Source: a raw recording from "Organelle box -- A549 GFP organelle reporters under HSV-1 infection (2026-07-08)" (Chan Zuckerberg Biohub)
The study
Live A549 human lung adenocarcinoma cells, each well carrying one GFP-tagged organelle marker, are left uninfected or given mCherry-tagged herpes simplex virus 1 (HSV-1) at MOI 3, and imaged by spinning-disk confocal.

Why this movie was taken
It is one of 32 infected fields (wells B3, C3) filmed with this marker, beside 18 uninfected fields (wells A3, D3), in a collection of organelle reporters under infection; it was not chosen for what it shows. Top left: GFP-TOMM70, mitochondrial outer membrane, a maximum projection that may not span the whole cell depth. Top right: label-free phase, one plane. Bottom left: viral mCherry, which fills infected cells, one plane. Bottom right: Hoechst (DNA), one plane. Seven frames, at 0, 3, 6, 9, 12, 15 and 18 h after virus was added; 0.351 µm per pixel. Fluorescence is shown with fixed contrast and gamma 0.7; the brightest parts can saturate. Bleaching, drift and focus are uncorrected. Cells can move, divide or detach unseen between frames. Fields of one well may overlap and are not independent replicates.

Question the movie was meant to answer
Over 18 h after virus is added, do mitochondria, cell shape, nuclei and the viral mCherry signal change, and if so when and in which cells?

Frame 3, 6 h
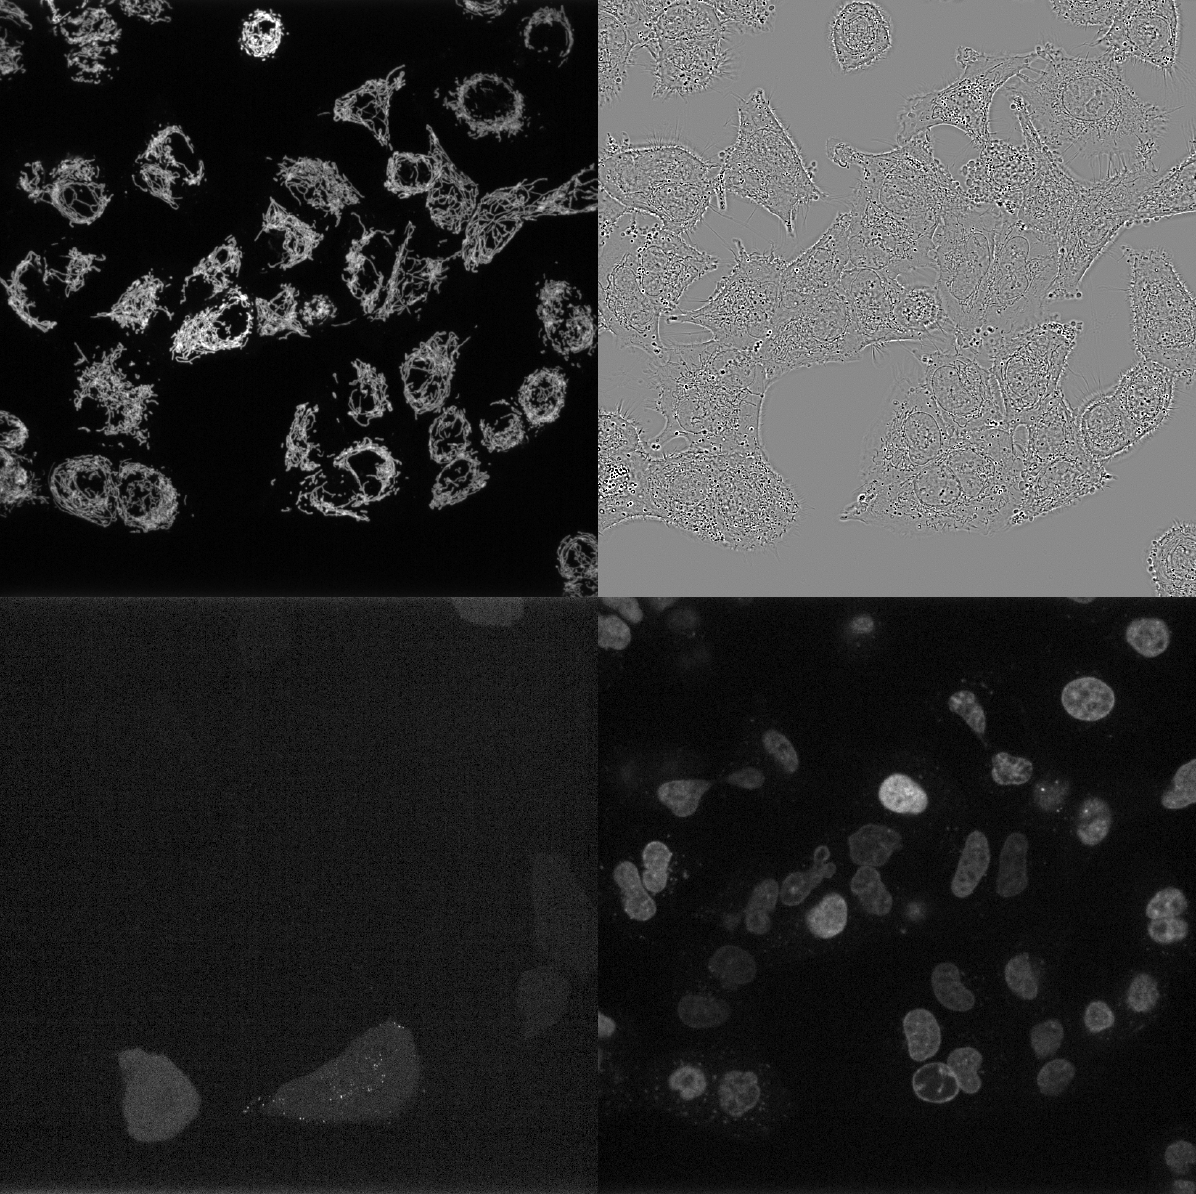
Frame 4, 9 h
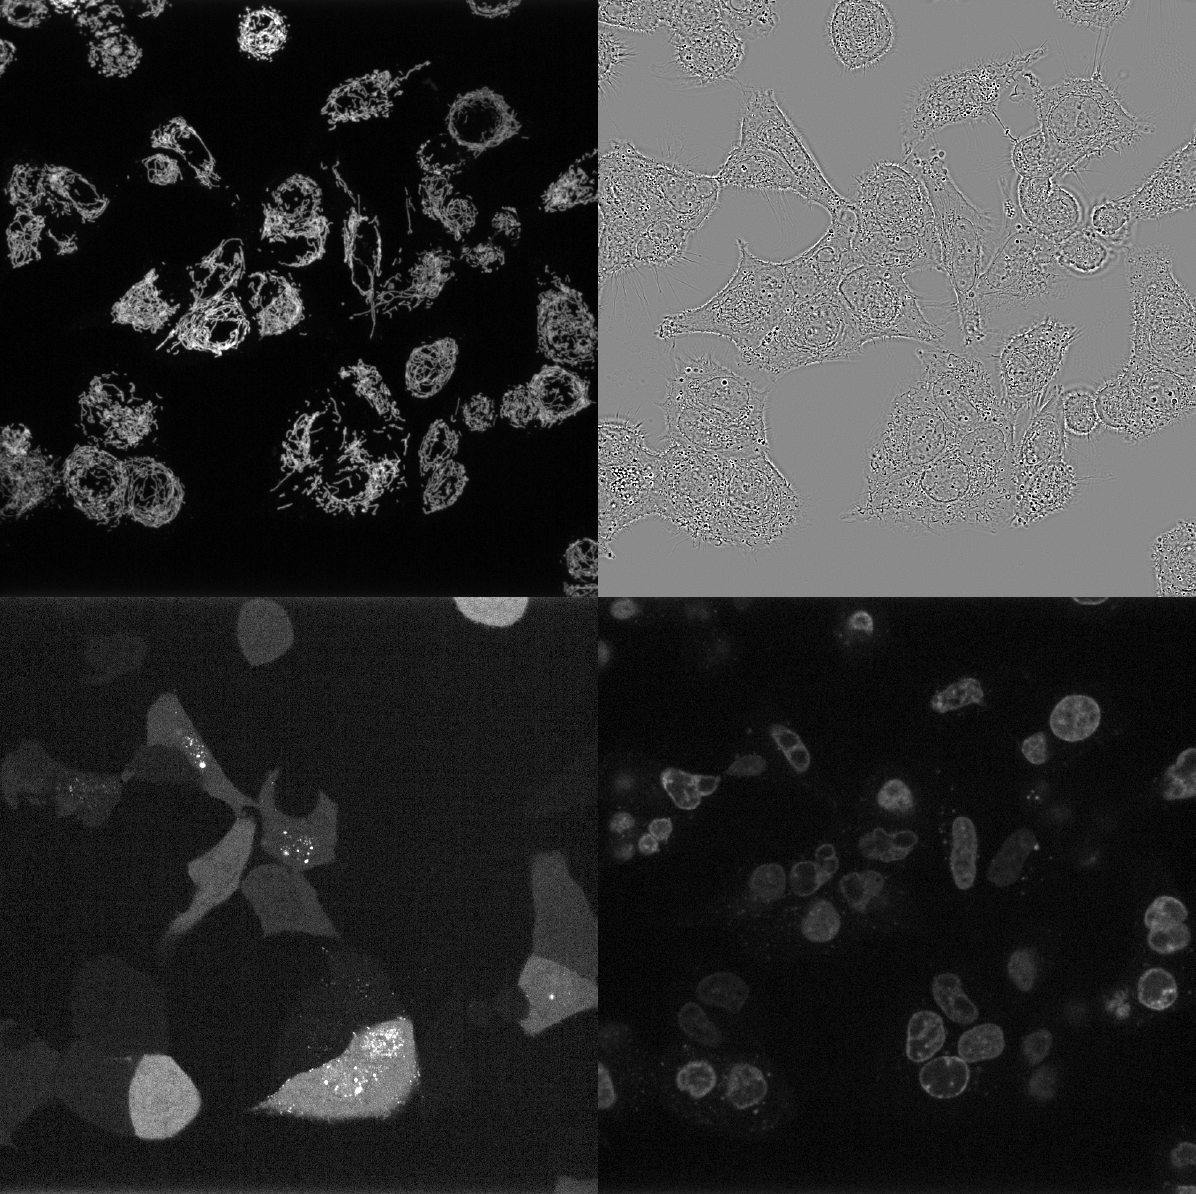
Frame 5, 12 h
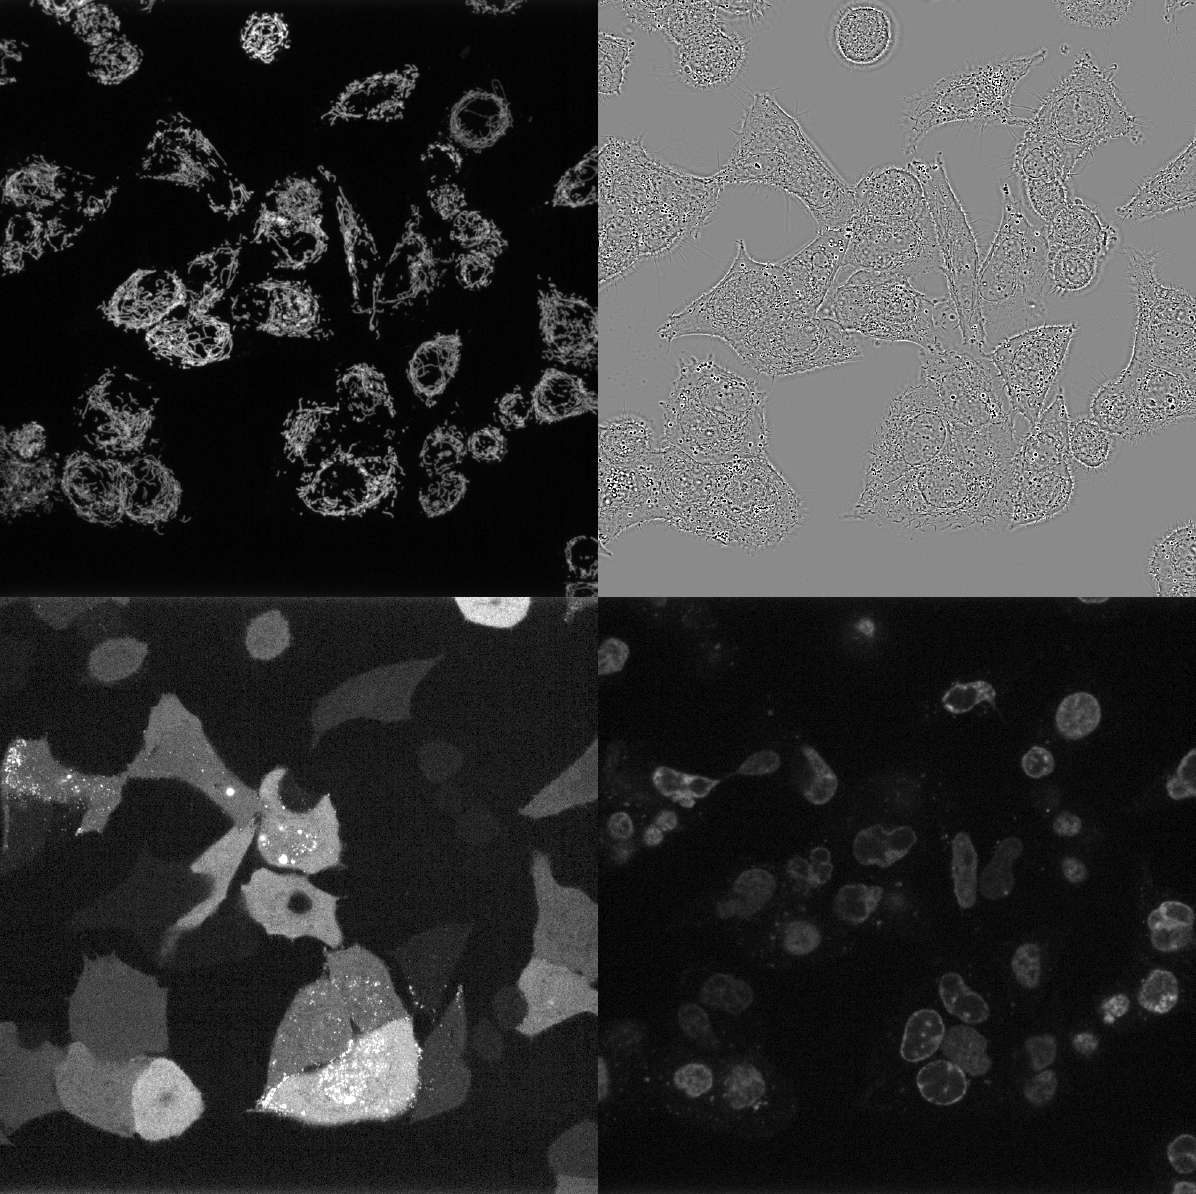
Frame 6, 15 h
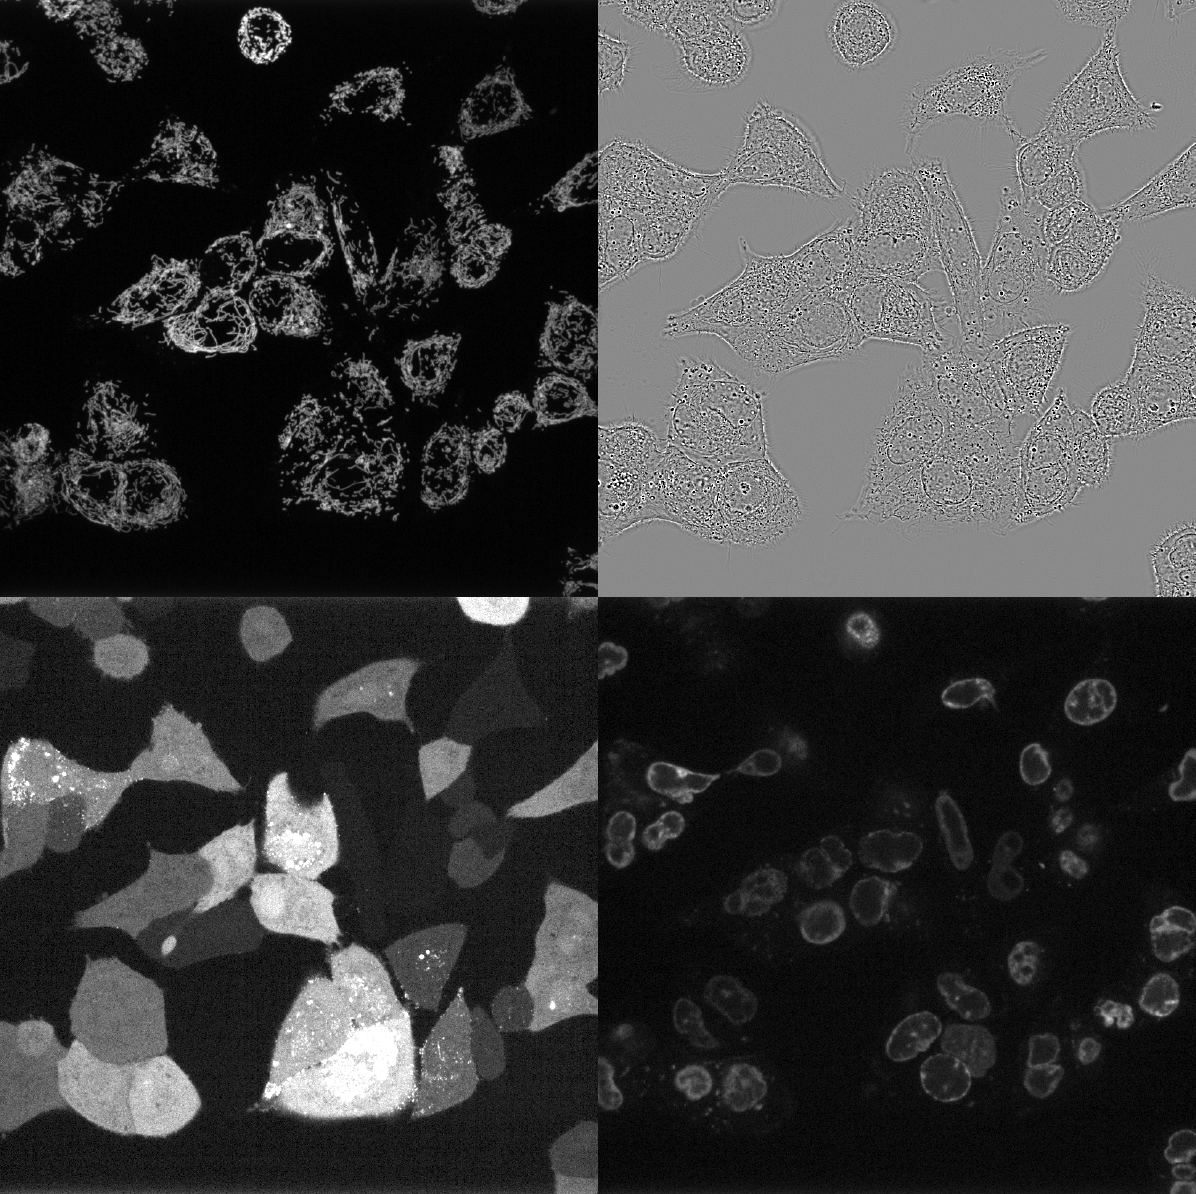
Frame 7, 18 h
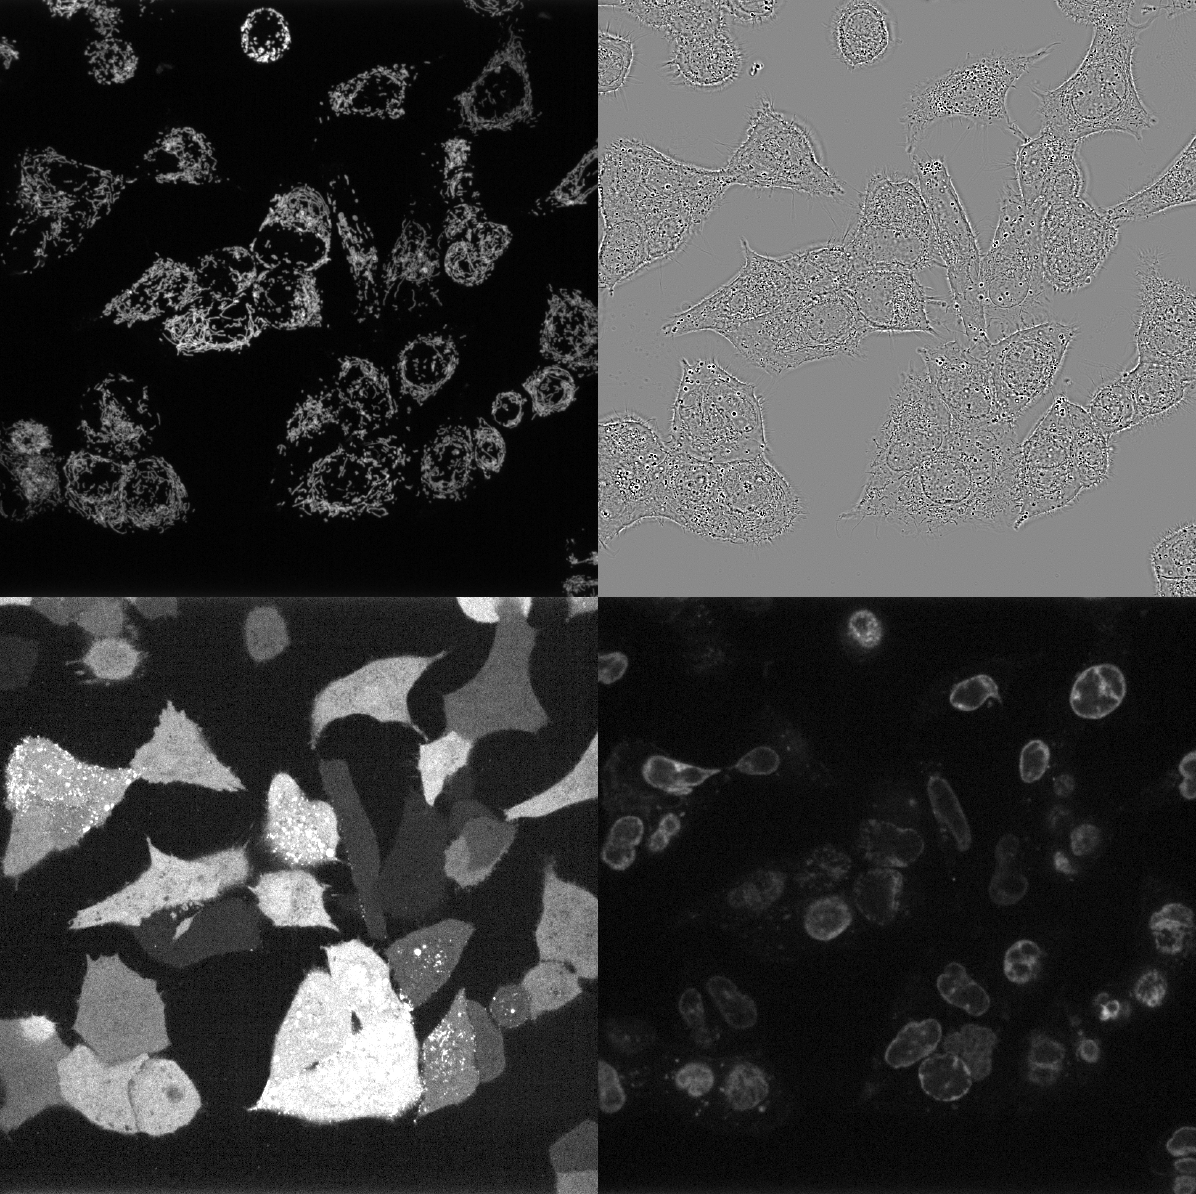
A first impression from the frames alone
MCherry puncta seem to appear in neighbours of the earliest expresser before those neighbours fill with diffuse mCherry. Seen: at 9 h small bright puncta lie just beyond the lower-tip cell, over neighbours whose cytoplasm is nearly mCherry-negative. At 12 h puncta also lie over very dim cells on its right flank, and by 15-18 h those flank cells hold many puncta with only moderate diffuse signal. Elsewhere, including the polygonal lower-left cell and the spindle-shaped cell, diffuse signal rises with few or no puncta. Inference: puncta may spread outward from the early producer as tagged particles, vesicles or membrane fragments taken up by neighbours, ahead of their own viral expression. HSV-1 is known to spread across cell contacts, but 9 h is early for much progeny. The puncta could instead lie in thin overlapping processes of the bright cell, or form in the neighbours themselves. The sample is one cluster.

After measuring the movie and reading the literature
Red viral dots in dim neighbouring infected cells
Some herpes-infected cells show bright red dots while their overall red glow is still faint, but a faint glow is usually there already, the first dotted cells had no brighter neighbour, and in a few clear cases the dots lie over the nucleus, so the cell's own virus is a likelier source than material passed from next door, although still images three hours apart cannot prove it.

The decisive tests (mixed labelled cells, expression block, fast z-stacks) cannot be run here. What can be counted leans against the first reader's inference without excluding it.

Small bright mCherry spots do lie over dim neighbours of an early HSV-1-infected A549 cell: at 9 h, peaks of 80-82 over diffuse levels of 31-33. Similar spots occur in three of three other infected fields and not in one uninfected field.

They rarely precede the diffuse signal. Searching for spot groups without requiring diffuse signal, 29 of 35 new groups already sat on diffuse mCherry more than 5 levels above background (99th percentile of empty areas: 3). The remaining six are one real spots-first cell, two groups near or on bare glass at 18 h, and three borderline or edge cases. The real one, in field C_3_0 at 9 h, has 12 spots, diffuse excess 3, and a bright punctate cell beside it. Its spots, however, lie over its own nucleus. One B_3_2 cell did the reverse, diffuse first and spots later.

A donor is not required. At 6 h, 2 of 16 red regions were strongly punctate, before any strongly bright cell existed in those fields. Spots within dim cells do not lean toward the brighter neighbour (mean rank 0.49, 16 cell-frames). In 4 of 18 dim cell-frames spots are concentrated over the nucleus (24/29, 14/17, 6/6, 4/4; selected after looking), but not in the rest as a whole (per-cell p = 0.39).

Against my reading: dim cells touching a punctate bright cell are punctate in 20/64 cases, those touching a smooth one in 4/32 (pooled p = 0.05 with repeated cells; no single time significant). New spot groups also lie nearer bright cells than dim area predicts (24 of 35 within 30 px, area share 48%; weaker when bright-cell edges are removed). In one cell, spots line the edge facing the bright cells. Transfer would do this; so would adjacent cells sharing state, dose or timing.

Seen: spots in dim cells, usually with diffuse signal, sometimes over nuclei. Untested: what they are, and where they came from. Single-plane mCherry rules out a projection effect, but faint diffuse signal below a few grey levels is lost on display, which favours seeing spots first, and single planes cannot place spots inside nuclei for certain.

Nearest known: nuclear spots of tagged HSV-1 capsid protein (PMC3432071). Vesicle transfer is also in print (PMC5923088). What is left as new is modest: in four infected fields, infected cells differ in being punctate or smooth at low expression.

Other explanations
1. Transfer of particles from bright punctate neighbours, about 17% as main cause. For: dim cells touching a punctate bright cell were punctate in 20/64 against 4/32 touching a smooth bright cell (pooled p = 0.050, cells repeated over frames; 9 h 4/16 vs 1/7, p = 1; 12 h 8/26 vs 0/6, p = 0.30; 15 h 8/22 vs 3/19, p = 0.17). Spot groups sit nearer bright cells. Triangular cell, 12 h: spots on the edge facing the bright cells (rank 0.12, 0/6 nuclear). All 41 spots in mCherry-negative pixels lay within 80 px of bright cells; some by 18 h are on cell-free glass, so particles or debris do exist outside cells. Against: points 1-5 above.
2. Shared state, lineage, viral dose or timing of adjacent cells: gives the same neighbour and proximity pattern under own synthesis. About 50% that it contributes. Lineage and state cannot be tested here.
3. Same-cell mCherry in lysosomes or autophagosomes: about 25% for non-nuclear spots. Red proteins persist in lysosomes (PMC10085801). No lysosome marker.
4. Overlapping thin processes of the bright cell: about 8%, edge spots only. Phase and later filling show separate nucleated cells. No z-stack of mCherry.
5. Noise, autofluorescence or display: below 3%. No spot groups in the uninfected field.

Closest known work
Nearest: PMC3432071 (opened, passages): fluorescent-protein-tagged HSV-1 capsid protein VP26 forms nuclear spots or aggregates depending on tag, cell type and stage. Same: bright viral-protein spots in nuclei of some infected cells. Differs: known fusion; here the fusion is unknown and most signal is diffuse. Left as new: only that, in these A549 fields, spots accompany very faint diffuse mCherry in some cells and not others.
PMC7948757 (opened, passages): gC-mCherry HSV-1; signal starts juxtanuclear, then spreads. Same: localised early structures from own expression. Differs: late glycoprotein, fibroblasts.
PMC5923088 (opened, passages): microvesicles from HSV-1-infected cells carry virions and are endocytosed by naive cells. Same: the proposed route. Differs: isolated vesicles, not neighbours filmed live.
PMC5742154 (opened, passages): review; L-particles deliver viral proteins to bystander cells. No filming of neighbours in the passages read.
PMC10085801 (opened, passages): red proteins persist in lysosomes. Worm, no virus.
PMC6570482 (opened, passages): HSV-1 single-cell heterogeneity; passages returned do not address puncta.
PMC4822280, PMC4536488 (not opened): HSV-1 vesicles; contact-dependent transfer.

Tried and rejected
- A cut-off of >3 puncta per 1000 px lost plainly punctate cells; 0.8 was used.
- The dim-cell table admits only cells already above background, so it cannot test 'before diffuse'. A check was added, finding spot groups without requiring diffuse signal. It corrected my first draft: the C_3_0 cell is a real spots-first case.
- A check compares the same place, not tracked cells, so movement can mimic prior signal; some groups are fuzzy edges of bright cells.
- 'Puncta are generally nuclear' rejected (per-cell p = 0.39).
- Total spot counts in bright cells are not used: shot noise inflates them.
- Segmentation merges touching cells, so cell and region counts are approximate.
- Image handling: mCherry is one plane, not a projection or average, so overlap within a projection cannot create the spots. Spots above or below a nucleus, or leaving and entering the plane, cannot be excluded, and the Hoechst plane is assumed to be the same. Gamma, fixed contrast and downsizing can hide diffuse signal under a few grey levels, so spots outlast diffuse signal in visibility: this could create a false 'spots first'. The 3 h gap hides order.

